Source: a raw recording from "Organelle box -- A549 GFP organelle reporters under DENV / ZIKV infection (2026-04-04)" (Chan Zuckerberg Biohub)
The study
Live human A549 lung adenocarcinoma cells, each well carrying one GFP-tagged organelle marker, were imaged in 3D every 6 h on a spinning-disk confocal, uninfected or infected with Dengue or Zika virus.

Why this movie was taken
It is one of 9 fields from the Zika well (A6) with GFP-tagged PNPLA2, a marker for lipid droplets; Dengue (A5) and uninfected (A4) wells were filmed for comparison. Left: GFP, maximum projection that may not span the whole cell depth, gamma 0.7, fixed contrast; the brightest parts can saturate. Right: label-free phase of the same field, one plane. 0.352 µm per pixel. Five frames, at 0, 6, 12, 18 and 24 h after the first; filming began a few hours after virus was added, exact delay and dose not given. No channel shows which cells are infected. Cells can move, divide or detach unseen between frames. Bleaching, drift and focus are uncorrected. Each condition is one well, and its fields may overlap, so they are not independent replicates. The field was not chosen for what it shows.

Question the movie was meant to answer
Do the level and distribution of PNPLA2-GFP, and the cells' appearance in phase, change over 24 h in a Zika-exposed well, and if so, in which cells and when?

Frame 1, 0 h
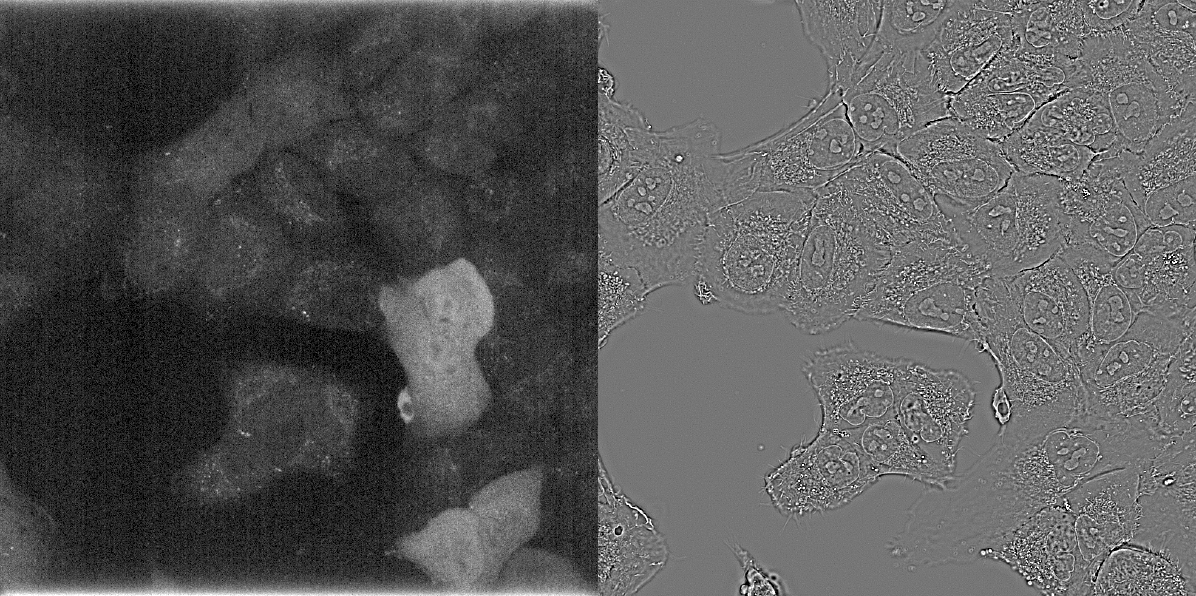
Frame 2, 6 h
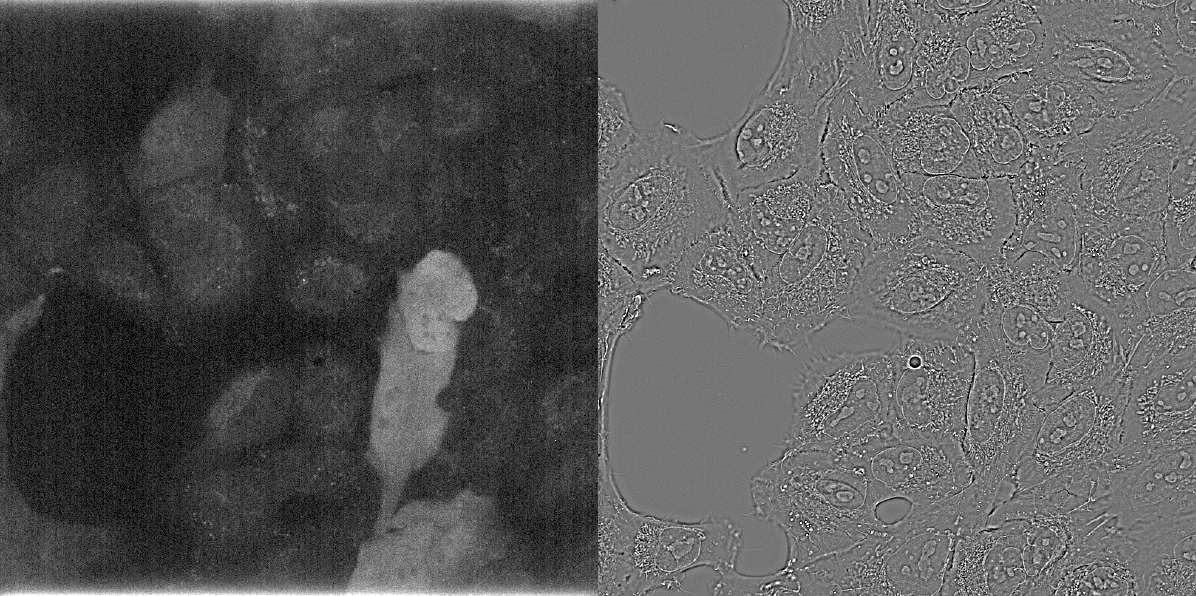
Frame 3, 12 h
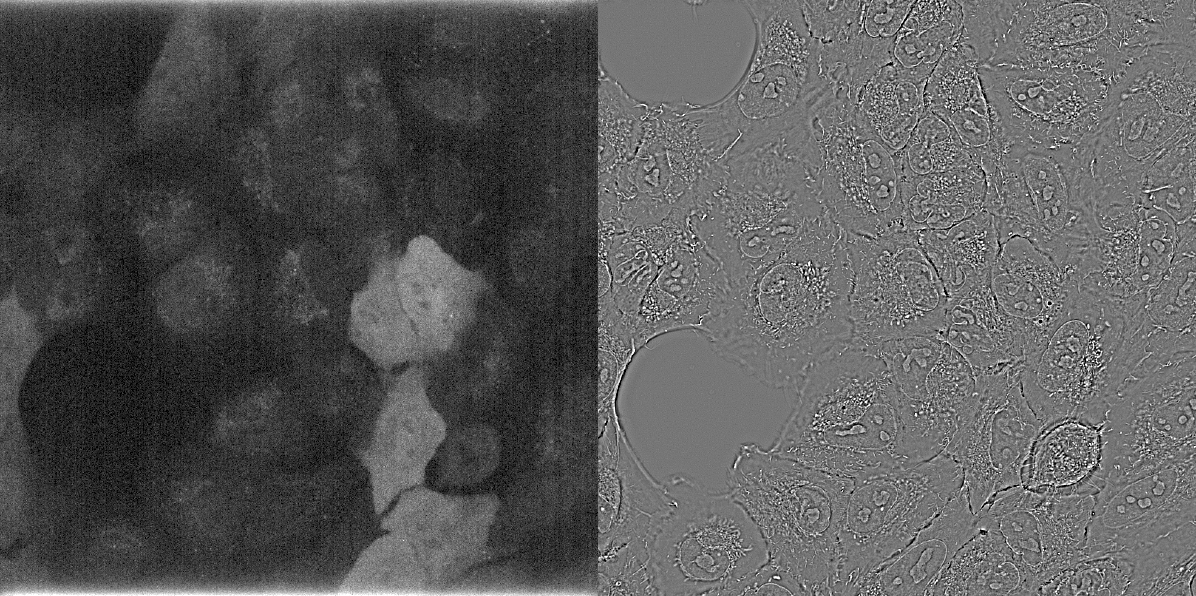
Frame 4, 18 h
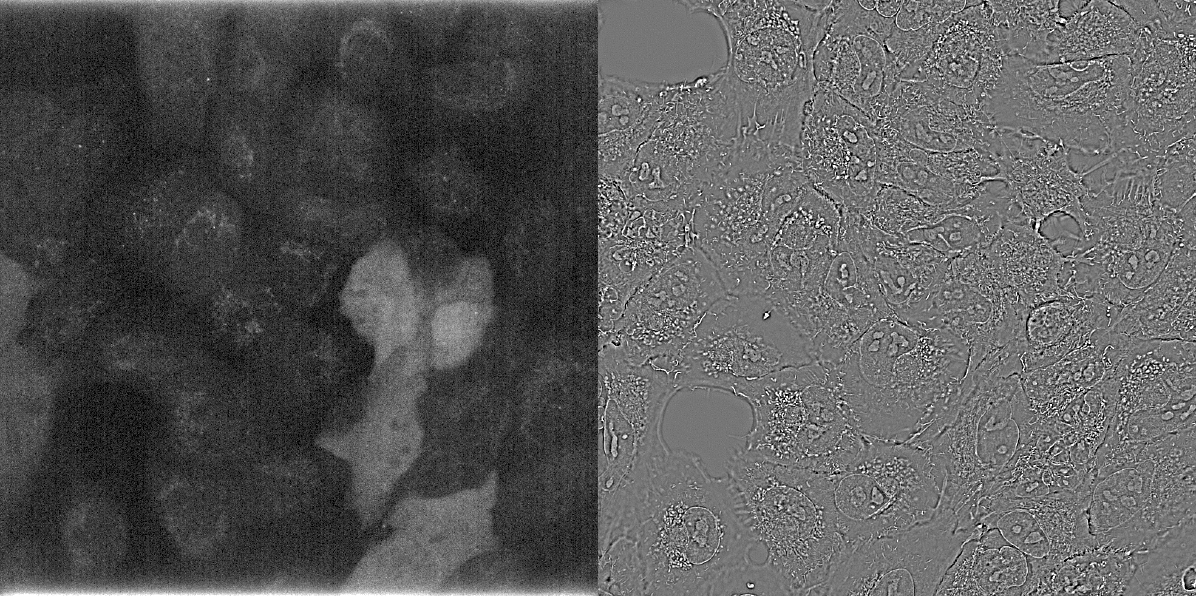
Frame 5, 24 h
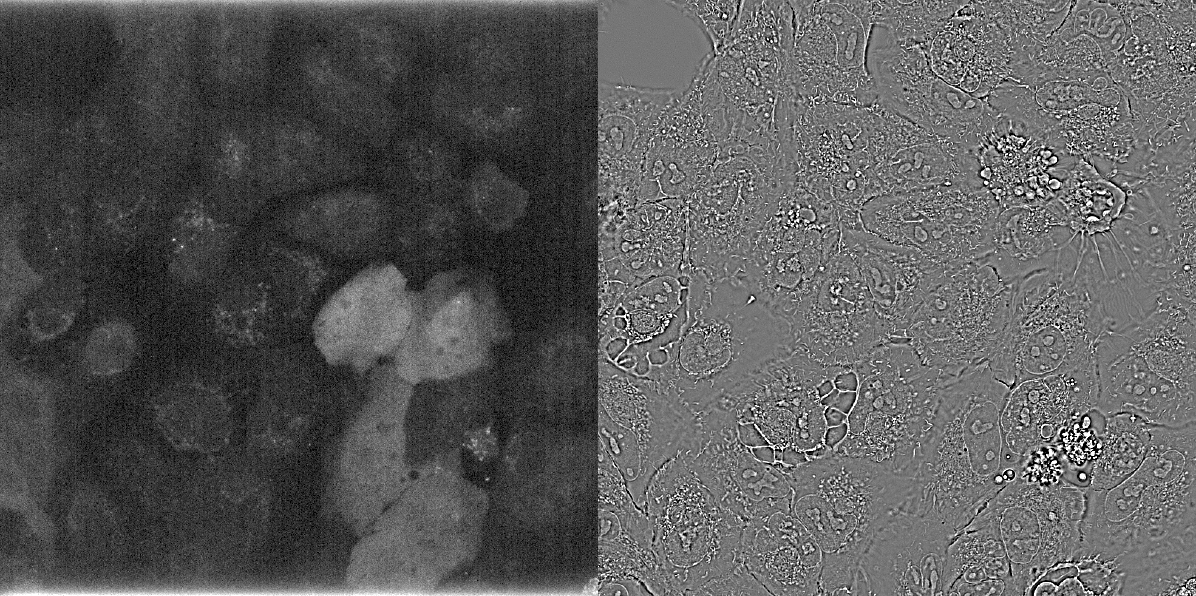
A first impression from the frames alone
Large clear compartments packed like foam along cell margins and contacts instead of around the nucleus. Seen: at 24 h clear, sharply walled compartments sit in rows at cell margins. Several share flattened, polygon-like walls, and one chain seems to follow a straight border between cells. PNPLA2-GFP is weaker there than in the adjoining cell body. None are evident at 18 h. Known: Zika can cause ER-derived vacuoles, generally described as filling cytoplasm around the nucleus. Inference: rows at contacts could instead be fluid trapped between neighbours, blebs squeezed against an adjoining cell, or swollen endosomes pushed outward. One phase plane cannot separate inside from outside, so the ER-vacuole reading should not be assumed.

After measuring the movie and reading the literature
Foam-like clear chambers edge some virus-exposed cells
One day into filming, a few lung cells in three Zika-exposed fields and one cell in a Dengue-exposed field were edged by clear chambers packed like foam, which were not seen in two uninfected fields; whether the chambers lie inside or between cells, and whether virus caused them, is untested.

What could not be tested comes first. Nothing here shows whether the chambers are inside or between cells, which membrane bounds them, or whether the cells are infected.

What is seen: at 24 h two nearby cells in the main Zika field are edged by clear chambers with bright, shared, often straight walls. The same area shows none at 12 or 18 h. The first reader's description holds with small corrections: the left cell is almost wholly in frame, and another cell separates the two. Twelve outlined chambers measure 5-46 µm². PNPLA2-GFP is lower over 12 of 12 than in the cell bodies, yet higher over 12 of 12 than in thin lamella. A projection carries light from other depths, so this does not settle the contents.

Foam or multi-chamber margins appear at 24 h in 4 of 4 virus-exposed fields and 0 of 2 uninfected fields. That contrast is weak: P = 0.07 even if fields were independent, and each condition is one well. Dengue rests on one cell. Single clear oval spaces occur earlier in exposed wells, and one in an uninfected field, so isolated clear spaces are not specific. Automated counts failed, and frames were judged by eye.

Inside or between? Of 4 clear foam cells, 2 have chambers in more than one tier, and 1 has cytoplasm-like material outside some chambers. Those signs favour swollen vacuoles, and the one retracting cell examined leaves fibres instead. But the main-movie chambers are mostly a single row, scalloped edges fit tethered retraction, and ZIKV_7 has an apparently intercellular chamber. I put intracellular vacuoles at about 50% and intercellular gaps at 40%. The first reader was right not to assume ER vacuoles; its alternatives remain open.

The nearest opened report is a review of ER-derived vacuoles in Zika-infected cells, with vacuolated progenitors and myoblasts in primary papers. Zika-infected A549 cells round from about 24 h after infection, which would also suit retraction. The key earlier Zika paper was not available. What is left as possibly new is only the marginal foam-like arrangement in A549 cells, not found in the titles and abstracts searched. The record reports no findings.

I score it as a real, repeated appearance, probably a new case of a known kind, with cause and location unresolved. The existing 3D stack is the first test; then extracellular dextran, ER and plasma-membrane markers, virus staining, and more uninfected wells.

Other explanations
1. Fluid gaps between a shrinking cell and its neighbours, divided by tethers: about 40%. For: chambers sit at contacts, single row in the main cells, compact bodies, low GFP in 12 of 12, rounded dying cells nearby, ZIKV_7 chambers. Against: one retracting cell in the main field leaves open fibres, not closed chambers; two-tier foam in 2 of 4 cells.
2. Blebs flattened against neighbours: about 5%. Blebbing cells in this field show bright granular beads instead; foam cells keep nuclei and nucleoli.
3. Fluid blisters under cells or a reconstruction artefact: about 5%. Low GFP over the same places, from a separate channel, argues against pure artefact; basal fluid is not excluded without the stack.
Separate question, virus or not: a culture, density or chance effect, about 35%. Only 2 uninfected fields from one well, one of them more confluent, and 4 of 4 against 0 of 2 is weak.

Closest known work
Nearest opened: PMC6971992 (passages), a review reporting ER-derived vacuoles filling Zika-infected cells before paraptosis-like death. Same: large vacuole-like compartments after Zika. Differs: no peripheral polygonal foam in the passages read, and here neither intracellular position nor infection is shown. PMC9555206 (passages): 217 of 247 Zika-positive neural progenitors (88%) had vacuoles; names HeLa, fibroblasts and astrocytes for the earlier report. PMC7508361 (passages): Zika-infected myoblasts vacuolated at 48 h by electron microscopy. PMC9431523 (passages): Zika-infected A549 cells round from about 24 h after infection; no vacuoles in passages read; supports the retraction rival as well. PMC9267113 (passages): a drug induces lucifer-yellow-filled vacuoles in A549, no virus. PMC8121593 (abstract opening only): vacuolated monocytes after Dengue exposure. PMC5470047 (Monel 2017, primary Zika vacuolization paper): tried, not in the open collection, so its images were not compared. Left as possibly new: only the marginal, foam-like arrangement in A549; not found in titles and abstracts searched.

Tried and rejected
Two automatic detectors: zero in uninfected fields but missed most visible chambers; the second found none in ZIKV_0 or DENV_7, where foam is obvious, so their zeros count for nothing. Seeded flood filling leaked or landed on walls; replaced by hand outlines. Phase grey inside chambers (medians 98-121, medium 118) does not identify the contents because walls cast halos. DENV_7 GFP gave only a visual dark band, unmeasured; GFP was not measured in ZIKV_7 or ZIKV_0. Neighbouring cell sizes were not measured, so the earlier remark that the outline matches a normal spread cell is dropped.

